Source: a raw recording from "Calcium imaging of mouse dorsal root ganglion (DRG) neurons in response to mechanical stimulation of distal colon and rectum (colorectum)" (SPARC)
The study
The authors keep mouse colorectum, spinal nerves and DRGs connected ex vivo in warm Krebs solution, stimulate the colorectum mechanically or chemically, and image sensory neurons to characterise colorectal afferents and where they lie in the ganglia.

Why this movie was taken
It is one of many recordings made to survey DRG responses to colorectal stimuli, and was not chosen for its content. It shows the T12 ganglion of a female mouse, 18.5 weeks, zymosan group (treatment not detailed here). VGLUT2 neurons express GCaMP6f (brighter when calcium rises); widefield. The stimulus, inferred from the file name, is probably graded distension (15 to 60 mmHg); onset times are not recorded. Only a small share of a ganglion's neurons serve the colon. Top: fluorescence, reduced in size. Bottom: same field, aligned, each spot's rise over baseline relative to its surroundings (black none, white 4%), lightly smoothed in space and time. It hides field-wide changes; focus shifts, movement or debris can light it up, and rings or crescents are probably dust. 175 frames, 0 to 34.8 s, about 0.2 s apart; one in 12 kept, so brief events can be missed. Scale unknown.

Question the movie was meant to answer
Does calcium change in any neurons of this ganglion during the recording, and if so where, when and for how long?

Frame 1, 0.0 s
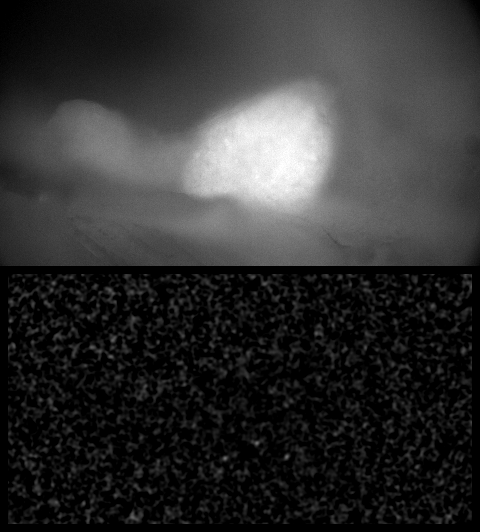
This is a T12 dorsal root ganglion, a packed cluster of sensory neuron cell bodies, still wired to the colorectum through spinal nerves. Each neuron sends one axon branch to peripheral tissue and another to the spinal cord. When the gut wall is stretched, mechanosensitive endings depolarise and fire. Spikes that invade the soma open voltage-gated calcium channels, and GCaMP6f brightens, then dims over roughly a second or more as calcium is cleared. VGLUT2 marks glutamatergic neurons, which make up most DRG neurons, but few here should serve the colon, so distension should recruit scattered single cells rather than the whole ganglion. Zymosan is used in other work to sensitise colorectal afferents; its effect cannot be judged from one recording.

The ganglion is the bright, finely granular mass, its grain probably reflecting many somata with resting GCaMP fluorescence. The dimmer tissue continuous with it is probably nerve or root, perhaps with out-of-focus tissue. Most neurons sit at baseline, but three small, separate spots within the ganglion already stand slightly above their surroundings. They could be neurons with ongoing or recent firing, since many DRG neurons are quiet at rest but some fire spontaneously; one frame cannot exclude noise or slight focus differences. No stimulus response can be claimed yet.

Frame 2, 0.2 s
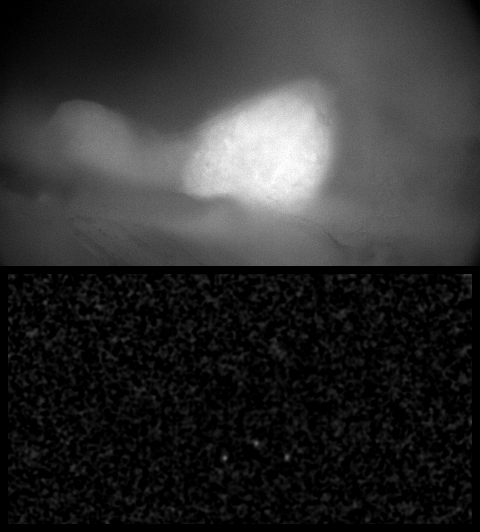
The same three spots stay raised in the lower part of the ganglion, one near its margin and two deeper in, while the speckle around them rearranges. This makes random noise a less likely explanation than it was at 0.0 s, although smoothing over time makes neighbouring frames partly share their signal. The simplest reading is three separate neurons whose calcium is already above baseline, probably from recent or ongoing firing. GCaMP6f should not fade much in 0.2 s, so the steady signal fits a soma still holding calcium but cannot tell continued spiking from slow clearance. A slight focus offset over bright cells also remains possible.

The spots stand out a little more clearly, but the change is too small to call a new rise. No other neuron has clearly joined them, so the rest of the ganglion shows no detectable local response, and nothing ties these three to the colorectum yet.

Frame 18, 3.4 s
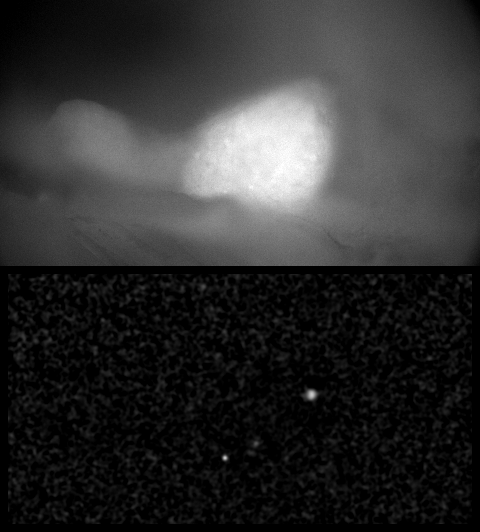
A previously quiet neuron has now fired, probably in a short burst. Its soma, on the side of the ganglion away from the dimmer nerve-like tissue, shows nothing at 2.4 s, is raised by 2.8 s and is the strongest signal at 3.4 s. Such a fast local rise fits spikes opening calcium channels faster than the cell can clear the calcium. Its broader spot could mean a larger soma or one lying slightly out of focus.

The three earlier cells now diverge. The middle one fires again first: its signal grows by more than half between 0.6 and 1.6 s, holds to about 2.4 s and then dims. The one at the lower margin sags close to background around 1.6 s, then from 2.6 s climbs well above its starting level, which suggests renewed firing. The third fades by about 1.8 s and stays down, as expected when calcium is cleared. These separate time courses weaken the shared focus-shift explanation. Two nearly coincident rises could reflect a common stimulus, but spontaneous firing remains possible without a known onset.

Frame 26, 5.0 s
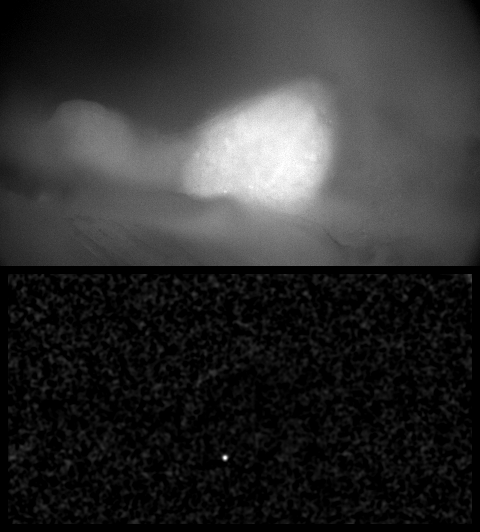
The two active neurons now part ways: one recovers while the other holds its calcium high. The soma on the side away from the nerve-like tissue dims clearly by 4.0 s, is barely detectable at 4.4 s and is back at background by 4.8 s. Its calcium was probably pumped out and taken up after a short burst, with no further spikes to replace it. The faint middle cell also finishes fading, by about 4.2 s.

The neuron at the lower margin instead climbs further and stays strong through 5.0 s. GCaMP6f in such somata usually returns to baseline within 1 to 2 s of a spike (PMC6513768), so a signal that holds this long suggests repeated spiking, although slower clearance after a larger load is possible. A sustained discharge would suit a slowly adapting afferent under maintained stretch, but ongoing spontaneous firing would look the same.

The faint streak along the ganglion's upper edge is probably slight tissue movement; it appears after this neuron's rise, so is unlikely to explain it.

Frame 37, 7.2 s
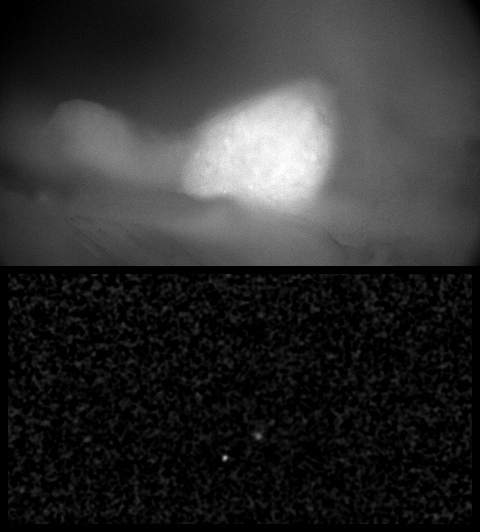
A neuron deeper in the ganglion now becomes active while the one at the lower margin begins to recover. The deeper soma is at background at 5.0 s, just detectable at 5.4 s, clear by 6.0 s and still raised at 7.2 s, probably because a run of spikes keeps calcium entering as fast as it is cleared. Its signal is weaker and more diffuse than its neighbour's, as expected if the cell lies below the focal plane and its light scatters through overlying tissue.

The lower-margin neuron holds its plateau to about 6.4 s, then dims but stays above baseline. Its firing has probably slowed or stopped, letting pumps and mitochondria lower calcium. One cell rises as the other falls, which a uniform focus shift would not readily explain. Staggered starts could mean different pressure thresholds or independent spontaneous firing; without the stimulus timing, the movie cannot decide.

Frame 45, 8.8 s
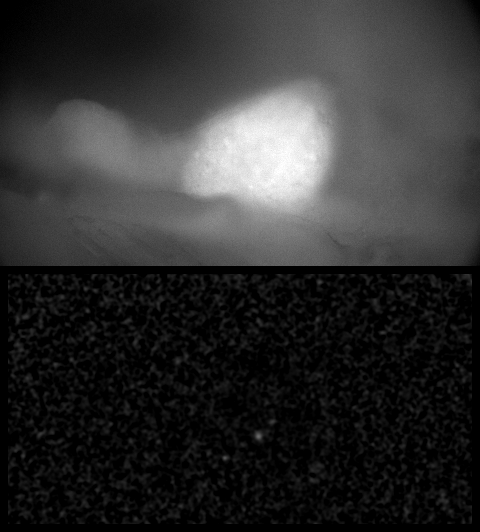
The lower-margin neuron is nearly finished recovering, while the deeper neuron still holds its calcium up. The marginal soma dims steadily from 7.2 s and by 8.6 to 8.8 s is only just above background. Its fall began after about 6.4 s, so clearance has taken over 2 s. That smooth decline fits pumps and mitochondria working through a large load after firing stopped, although a few late spikes could have prolonged it.

The deeper soma has been raised for more than 3 s. It is past its peak near 6.6 s, but its decline stalls: it sags slightly to about 7.6 to 8.0 s and is marginally firmer at 8.4 s. A single brief burst would probably have faded further by now, so continued or renewed spiking is more likely. Just beyond it, on the side away from the marginal cell, a faint small spot may be another neuron starting to respond, but it barely exceeds the noise. The weak, broad patch near the ganglion's opposite lower edge could be slight movement or focus change, so neither counts as a response yet.

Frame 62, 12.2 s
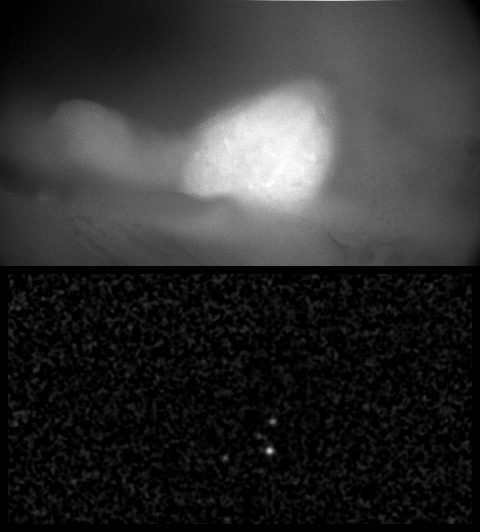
Activity is now passing among neighbouring neurons, with new cells rising as the deeper one recovers. The deeper soma dims clearly by 9.4 s and is only faint at 12.2 s, so its firing has probably slowed or stopped. The uncertain spot beside it at 8.8 s now looks like a real neuron: it strengthens by 10.4 s and stays raised, suggesting repeated spikes.

A third soma, nearer the lower margin, is barely above background at 10.0 s, is clear by 10.4 s and is the strongest signal from about 11.0 s on, probably sustained by continued discharge. A more diffuse cell near the upper edge, on the side away from the nerve-like tissue, is raised for little over a second, from about 9.6 to 10.8 s, which fits a short burst. The marginal neuron lingers weakly, then brightens briefly near 11.6 s, perhaps from a few more spikes.

Such staggered onsets argue against one focus shift. They could reflect different thresholds during rising pressure, independent spontaneous firing or, less likely, coupling between neighbours.

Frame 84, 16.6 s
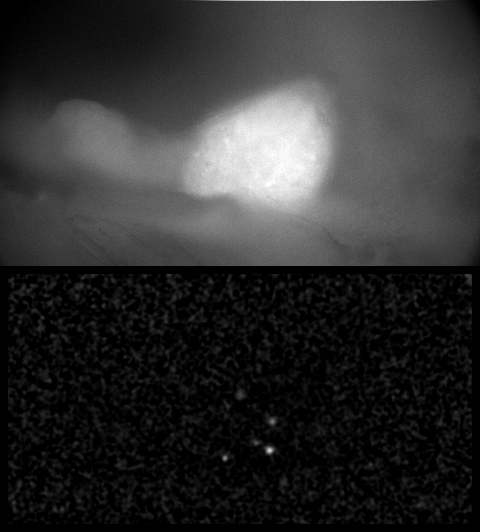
The neurons now show two firing patterns, one sustained and one intermittent. The strongest soma, near the lower margin, has held its plateau since 11.0 s, so it is probably still spiking steadily. The neuron deeper in is weaker but stays raised, dipping slightly near 13.6 s before recovering, as a slower or uneven discharge would do.

Other cells fire in bouts. The lower-margin neuron falls to near background by 13.0 s, then brightens sharply by 16.6 s, so fresh spikes have probably reloaded it with calcium. The middle cell that was active in the first seconds fires again from the same place: it reappears by about 15.2 s, peaks near 16.0 s and is dimming at 16.6 s, after more than 10 s of quiet. A diffuse soma further into the ganglion, on its nerve-facing side, rises at 13.0 s, fades after 13.6 s and returns at 16.6 s. It lies well away from the diffuse cell of 9.6 to 10.8 s, so it is a different neuron, here joining in for the first time.

Such on-off firing fits a steady threshold crossing poorly. Spontaneous bursting or fluctuating gut-wall tension could each explain it.

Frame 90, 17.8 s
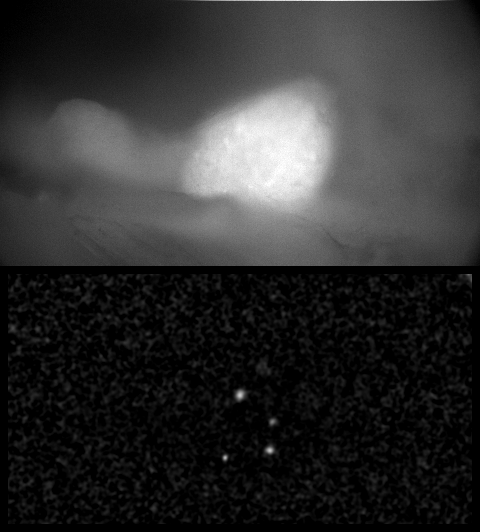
The diffuse soma further into the ganglion has just fired its strongest burst yet. Its faint signal at 16.6 s is lost by 17.0 s, then reappears weakly at 17.6 s and is among the brightest by 17.8 s. The same place lighting up repeatedly points to one cell firing in bouts. The earlier weak signal was probably one or a few spikes, and this steep rise probably reflects many spikes packed together, loading calcium faster than it can be cleared.

The lower-margin neuron reaches its peak near 17.2 to 17.4 s and is dimming by 17.8 s, so its burst is probably ending. The small soma beside the recovered deep neuron finishes fading, while the two sustained neurons stay raised, presumably still spiking. These opposing changes again favour independent firing over a focus shift. A faint, broad patch at the ganglion's upper edge from about 17.2 s could be a deep neuron, but slight edge movement is equally likely.

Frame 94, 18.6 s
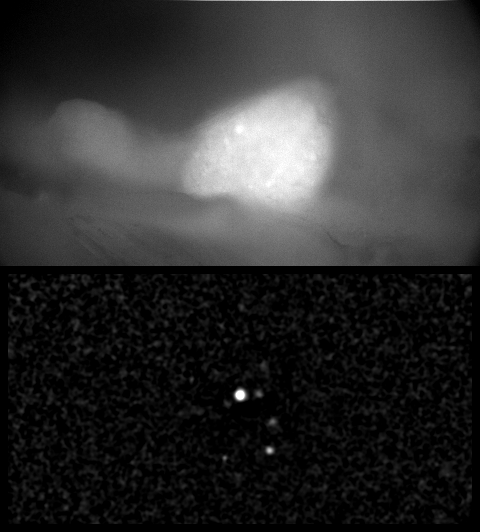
The diffuse soma further into the ganglion is now firing very hard: its calcium climbs past every other cell by 18.0 s and stays high to 18.6 s. It even stands out in the plain fluorescence, where it is about 10% above baseline and levelling off, so this is a real rise inside one neuron. A run of closely spaced spikes probably keeps calcium channels opening faster than pumps can respond, although signal size alone is a poor guide to spike number because it varies between DRG neurons with indicator level and calcium buffering (PMC6513768).

A small soma beside it, toward the side away from the nerve-like tissue, appears weakly at 18.2 s and is clearer by 18.6 s. It may be firing independently or be coupled to its active neighbour, as spatially clustered firing has been described in DRGs after nerve injury (PMC12140901); scattered light is less likely for such a separate spot, but possible. A fainter spot on the other side remains uncertain.

The lower-margin neuron keeps clearing calcium and has lost about half of its signal. Of the two sustained neurons, the one near the lower margin holds while the deeper weakens slightly.

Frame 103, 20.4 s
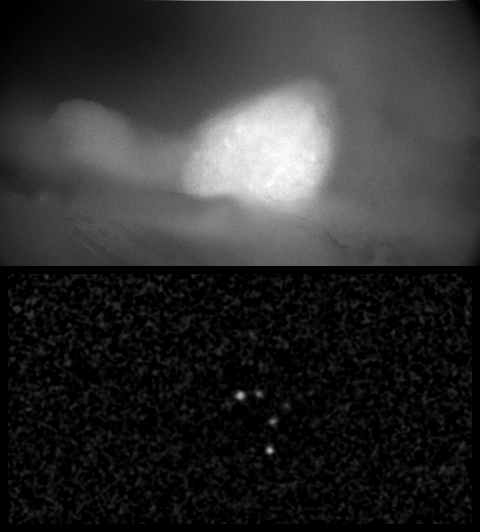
The diffuse soma further into the ganglion is now recovering from its intense burst. Its fluorescence, followed outside the clipped display, is highest from about 18.6 to 19.0 s, begins to fall by 19.4 s and is down by half at about 20.2 s; by 20.4 s the cell hardly stands out in the plain fluorescence. Its spiking has probably stopped or slowed sharply, leaving pumps and mitochondria to clear the load.

The small soma beside it dips a little around 19.6 s but stays raised while its neighbour loses most of its signal. This makes scattered light an unlikely explanation and favours a second neuron with its own firing; coupling is weakened but not excluded. The fainter spot on the other side dims along with the burst, so it could well be scatter.

The lower-margin neuron returns to background by about 20.0 s. The two sustained neurons remain raised, presumably still spiking. A faint spot near the deeper one at 20.4 s is too weak to call.

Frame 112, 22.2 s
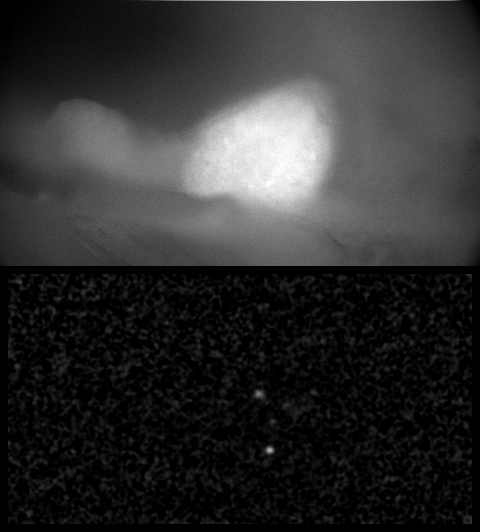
The diffuse soma further into the ganglion completes its recovery, and the long-active deeper neuron now starts to quiet down. The diffuse cell loses most of its remaining signal by 20.8 s and is barely above background at 21.6 s, nearly 3 s after its peak ended at about 19.0 s. That steady fall fits pumps and mitochondria clearing a large load with few or no new spikes.

The small soma beside it stays raised, and looks slightly stronger at 22.2 s, with its neighbour silent. Its light therefore cannot be scatter from that cell, and its own continued spiking is the likeliest source.

The deeper sustained neuron dims from about 21.2 s and is faint by 22.2 s, so its firing has probably slowed after more than 10 s. The one near the lower margin holds its plateau, so the two do not share one time course. The faint spot near the deeper neuron is clearest around 21.0 to 21.2 s, now well above the noise, then weakens, probably reflecting a few spikes in another cell.

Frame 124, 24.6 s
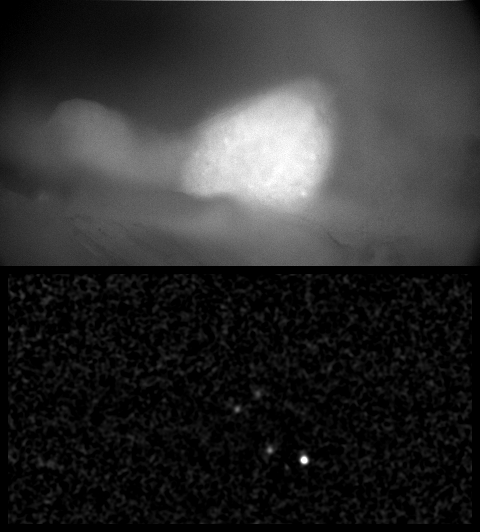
A neuron at the lower margin, on the side away from the nerve-like tissue, now fires hard. Its soma is at background at 23.0 s, appears by 23.4 s, is strong by 23.8 s and reaches the top of the display range by 24.6 s, when it also stands out in the plain fluorescence. Such a steep, continuing climb suggests closely spaced spikes, and its compact outline suggests a cell near the focal plane. It lies at the far end of the margin from the marginal neuron that burst earlier, so it is a different cell, silent until now.

The long-active neurons wind down. The deeper one is gone by 23.0 s, and the one near the lower margin dims gradually, ending a plateau of about 12 s; its firing has probably slowed. The small soma that outlasted the diffuse cell also weakens by 24.6 s, just as a spot on its nerve-facing side rises from about 24.0 s. That spot sits beyond the edge of the diffuse cell, so it is probably another neuron beginning to fire. This turnover still fits independent firing, with no stimulus link established.

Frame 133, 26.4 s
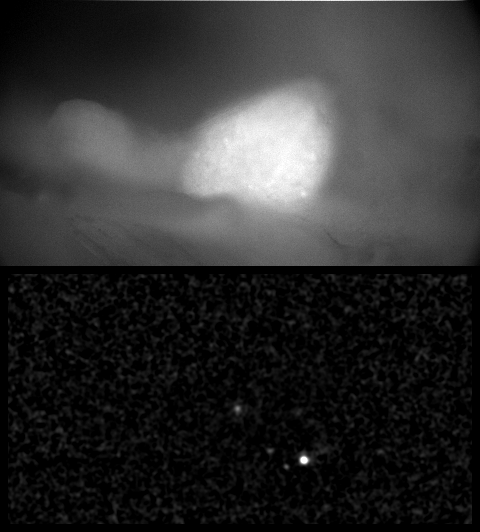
The intensely active neuron at the lower margin passes its peak and starts to recover. In the plain fluorescence it keeps climbing to about 25.4 s, some 14% above baseline, and by 26.4 s has lost roughly a fifth of that, while the clipped display stays at its maximum throughout. Its firing has therefore probably slowed since about 25.6 s, with pumps and mitochondria beginning to win.

Its long-active neighbour keeps recovering, dimming in steps to a faint remnant by 26.4 s, as expected if spiking is tapering off rather than stopping abruptly. Between these two, right at the margin, a small soma emerges by 25.2 s and persists, so it is probably another neuron firing modestly; its compact, separate spot makes scatter less likely. A hazy patch on the strong cell's other side, from about 25.8 s, could be scatter or slight movement.

Further in, the small soma that outlasted the diffuse cell is gone by about 25.6 s, while the spot on its nerve-facing side stays raised, probably through repeated spikes. These neighbours therefore still follow separate time courses.

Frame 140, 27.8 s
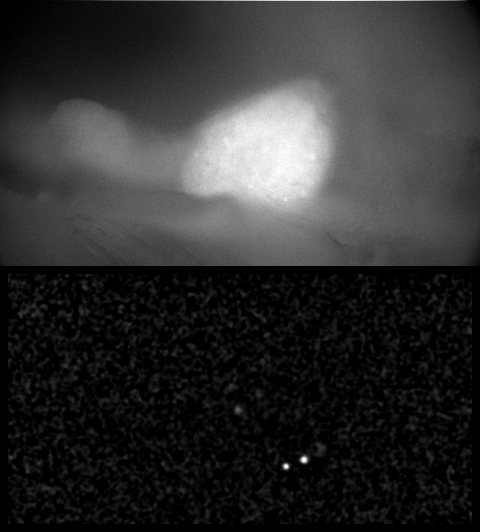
The small neuron between the strong marginal cell and its long-active neighbour now switches from modest to intense firing. Its soma brightens from about 26.8 s, is strong by 27.2 s, and by 27.8 s nears the top of the display range and stands out in the plain fluorescence. The earlier weak signal was probably sparse spiking, now replaced by a denser burst that loads calcium faster than it is cleared.

The strong cell goes on falling steadily and has lost more than half of its peak rise by 27.8 s. GCaMP6f in such somata usually recovers within 1 to 2 s (PMC6513768), so this slower fall fits a large load or spiking that tapers off. One compact cell rising as its neighbour falls rules out scatter and fits independent firing, although delayed coupling remains possible. The hazy patch beyond the strong cell persists as that cell dims, making scatter less likely; a deep neuron or slight movement could explain it.

The long-active neighbour fades to about background by the end of the interval. Further in, the nerve-facing spot weakens slightly, while the small soma beside it, the one that outlasted the diffuse cell, returns briefly around 27.2 s, probably with a few spikes.

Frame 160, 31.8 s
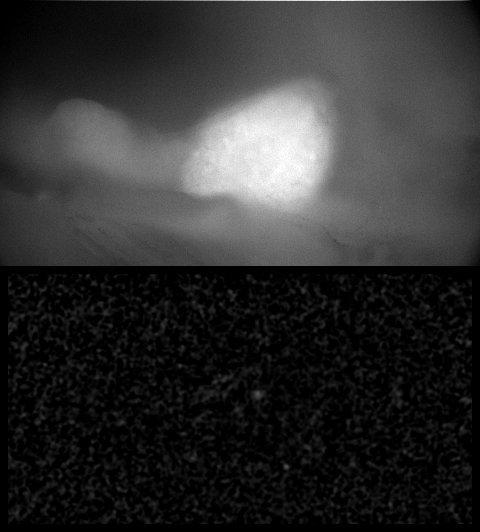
The two intensely active neurons at the lower margin have now largely recovered, and the ganglion falls close to quiet before one cell deeper in becomes active again. In the plain fluorescence the smaller of the two peaks only near 28.0 s and then loses half its rise in about 1.3 s, whereas its larger neighbour, already falling since about 25.5 s, takes about 2 s to halve. They reach similar low levels by 30.4 s, but did not start to recover together, which argues against one shared drive switching off. The smaller cell probably stopped firing more abruptly, or clears calcium faster. A weak signal in the smaller cell at 31.8 s, in the same place, could be a few spikes or noise.

Further in, the nerve-facing spot fades from 28.4 s and is lost in the noise by 30.4 s. The soma beside it rises again by 31.2 s and persists at 31.8 s, at the position it has held since 18 s, so the same neuron has probably fired again, modestly. The faint streak nearby is more likely slight movement than a cell.

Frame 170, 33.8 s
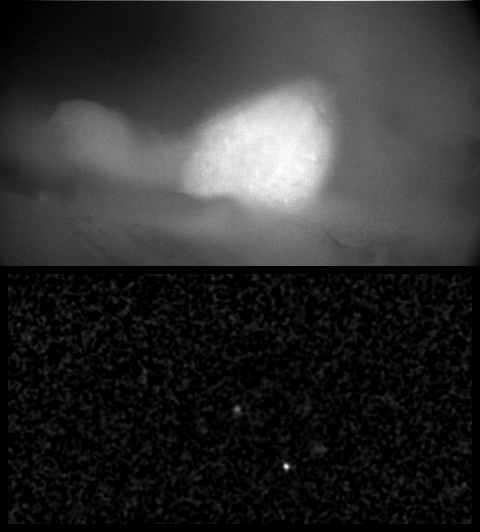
A neuron at the lower margin now switches from weak activity to a strong burst, while activity further in passes from one cell to another. The marginal soma stays faint but fixed in place from 31.8 to 32.2 s, brightens by 32.8 s and climbs steeply to 33.8 s, when it also shows as a bright point in the plain fluorescence. The 31.8 s flicker was therefore probably a few spikes rather than noise, followed by denser firing that outpaces calcium clearance. It is the smaller of the two marginal cells that had just recovered: its position is unchanged, so this neuron was ready to burst again within about 4 s of passing its last peak.

Further in, the modestly active soma fades after 32.6 s and is lost by 33.8 s. The soma on its nerve-facing side, active from about 24 to 30 s, comes back by 32.8 s and strengthens, probably through repeated spikes. A hazy patch beyond the marginal cells shows again from about 33.2 s; it lies where the haze of 25.8 to 27.8 s was, so a deep neuron is possible, and slight movement is the alternative. These staggered changes still favour separate firing, with no established stimulus link.

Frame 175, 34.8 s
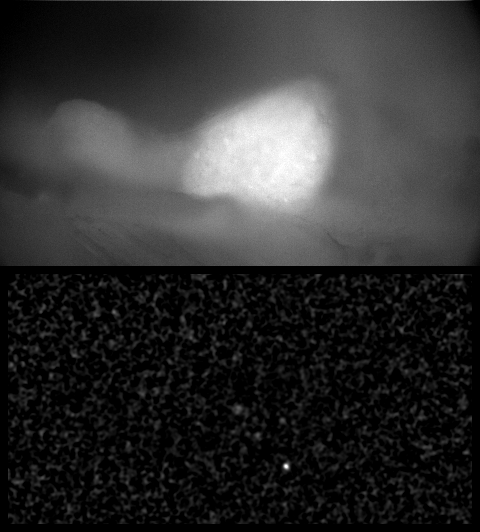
The recording ends with the lower-margin neuron still heavily loaded with calcium while the cell further in stays active, only slightly weaker. The marginal soma holds its level from 33.8 to 34.8 s and remains a bright point in the plain fluorescence, so its spiking probably continues; when it would recover is not captured.

The nerve-facing soma loses only a little of its signal by 34.8 s, so its spikes may be thinning out. Between the two, a small spot appears by 34.4 s and strengthens to the end, at the position of the deeper neuron that was active from 5.4 to about 12 s; that cell has probably started to fire again after some 20 s of quiet. The hazy patch fades while the marginal cell stays bright, so scatter from that cell is unlikely. Speckle strengthens across the whole field at 34.8 s, probably because smoothing has fewer frames at the end, so new faint spots seen only there are not responses.

Overall, a small set of neurons fired in staggered bouts of about one to over ten seconds, while most showed no detectable local rise. Spontaneous activity and colorectal drive remain unresolved.

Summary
The ganglion houses sensory neuron somata whose axons run to peripheral tissue and spinal cord. Spikes reaching a soma open calcium channels. GCaMP6f brightens while entry outpaces clearance, then dims over seconds as pumps and mitochondria remove the load.

A small set of neurons fired in staggered bouts while most showed no detectable local rise; usually two to four were active at once. A lower-margin neuron on the nerve-like side was active at 0.0 s, held a plateau around 4 to 6.4 s, and rose again near 11.6 and 17 s. A middle cell peaked near 1.6 s and again near 16 s. A deeper soma was raised from about 5.4 to 12 s and was rising again at the end. Two others stayed raised for over 10 s, from about 9 to 22 s and 10.4 to 26 s, probably through sustained spiking. A diffuse soma peaked at 18.6 to 19 s, about 10% up. Two neurons further along the lower margin followed: one rose from 23.4 s, peaked near 25.4 s (14%) and recovered over about 5 s; its smaller neighbour peaked near 28 s, recovered faster and burst again from 32.4 s.

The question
Yes: calcium rose in about fourteen separate somata, all within the ganglion, for about one to over ten seconds each. The movie answers this clearly for the strongest cells, which also stand out in plain fluorescence: the diffuse soma at 18.6 s, a lower-margin soma at 25.4 s and its neighbour at 28 and 34.8 s. Fixed positions with separate time courses, as at 7.2 and 18.6 s, argue against focus shift.

It answers partly for faint, brief spots, which approach noise. Signal height is a poor guide to spike number, because it varies between DRG neurons (PMC6513768). Some activity runs past the recording's start or end, and durations depend on an uncertain frame rate.

Whether distension drove any response is not answered, because stimulus times are missing. Ongoing activity fits better than stimulus-locked firing: onsets are spread through the recording, and the number of active cells never steps up as graded pressure might make it. Earlier work from this preparation used 5 s pressure steps (PMC6513768), but no clear common step-like pattern appears. Another distension run and two mucosal-shear runs of the same ganglion show similar scattered bouts, and at least seven of the fourteen positions are active in one or more of them. Some cells could still be colorectal afferents.

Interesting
1. The same soma bursts repeatedly. The lower-margin cell on the nerve-like side fires in about four bouts, and the middle cell, the deeper soma and the small marginal cell return after 4 to 20 s. The first is also active in all three other recordings checked, whichever stimulus was used. This could be intrinsic bursting, ongoing input from the periphery or fluctuating gut-wall tension. Recurrence is certain, the cause is not. Longer recordings with simultaneous pressure, before and after blocking or cutting the spinal nerve, would separate them: intrinsic bursting should survive the cut. Lidocaine on the nerve has been used in this way to silence spontaneous DRG firing in inflamed mice (PMC11017743).

2. Sustained and bursting cells coexist. Some held modest plateaus for over 10 s while others loaded steeply and recovered in seconds. As GCaMP6f in these somata usually recovers in 1 to 2 s (PMC6513768), the plateaus probably need continuing spikes. They could be different afferent classes or calcium-handling types. The patterns are clear, the classes a guess. Repeated known distension with soma or single-fibre recording, then marker staining, would test this.

3. Two lower-margin neighbours fired in sequence, the second peaking about 2.6 s after the first, when the first had already lost more than half its rise. Their separate rises and falls fit independent firing; delayed coupling or chance cannot be excluded, and confidence is low from one pairing. The smaller one also burst alone at 32.4 to 34.8 s, so it does not need its neighbour. Repeat trials, with and without gap-junction block and with nerve block, would test it.

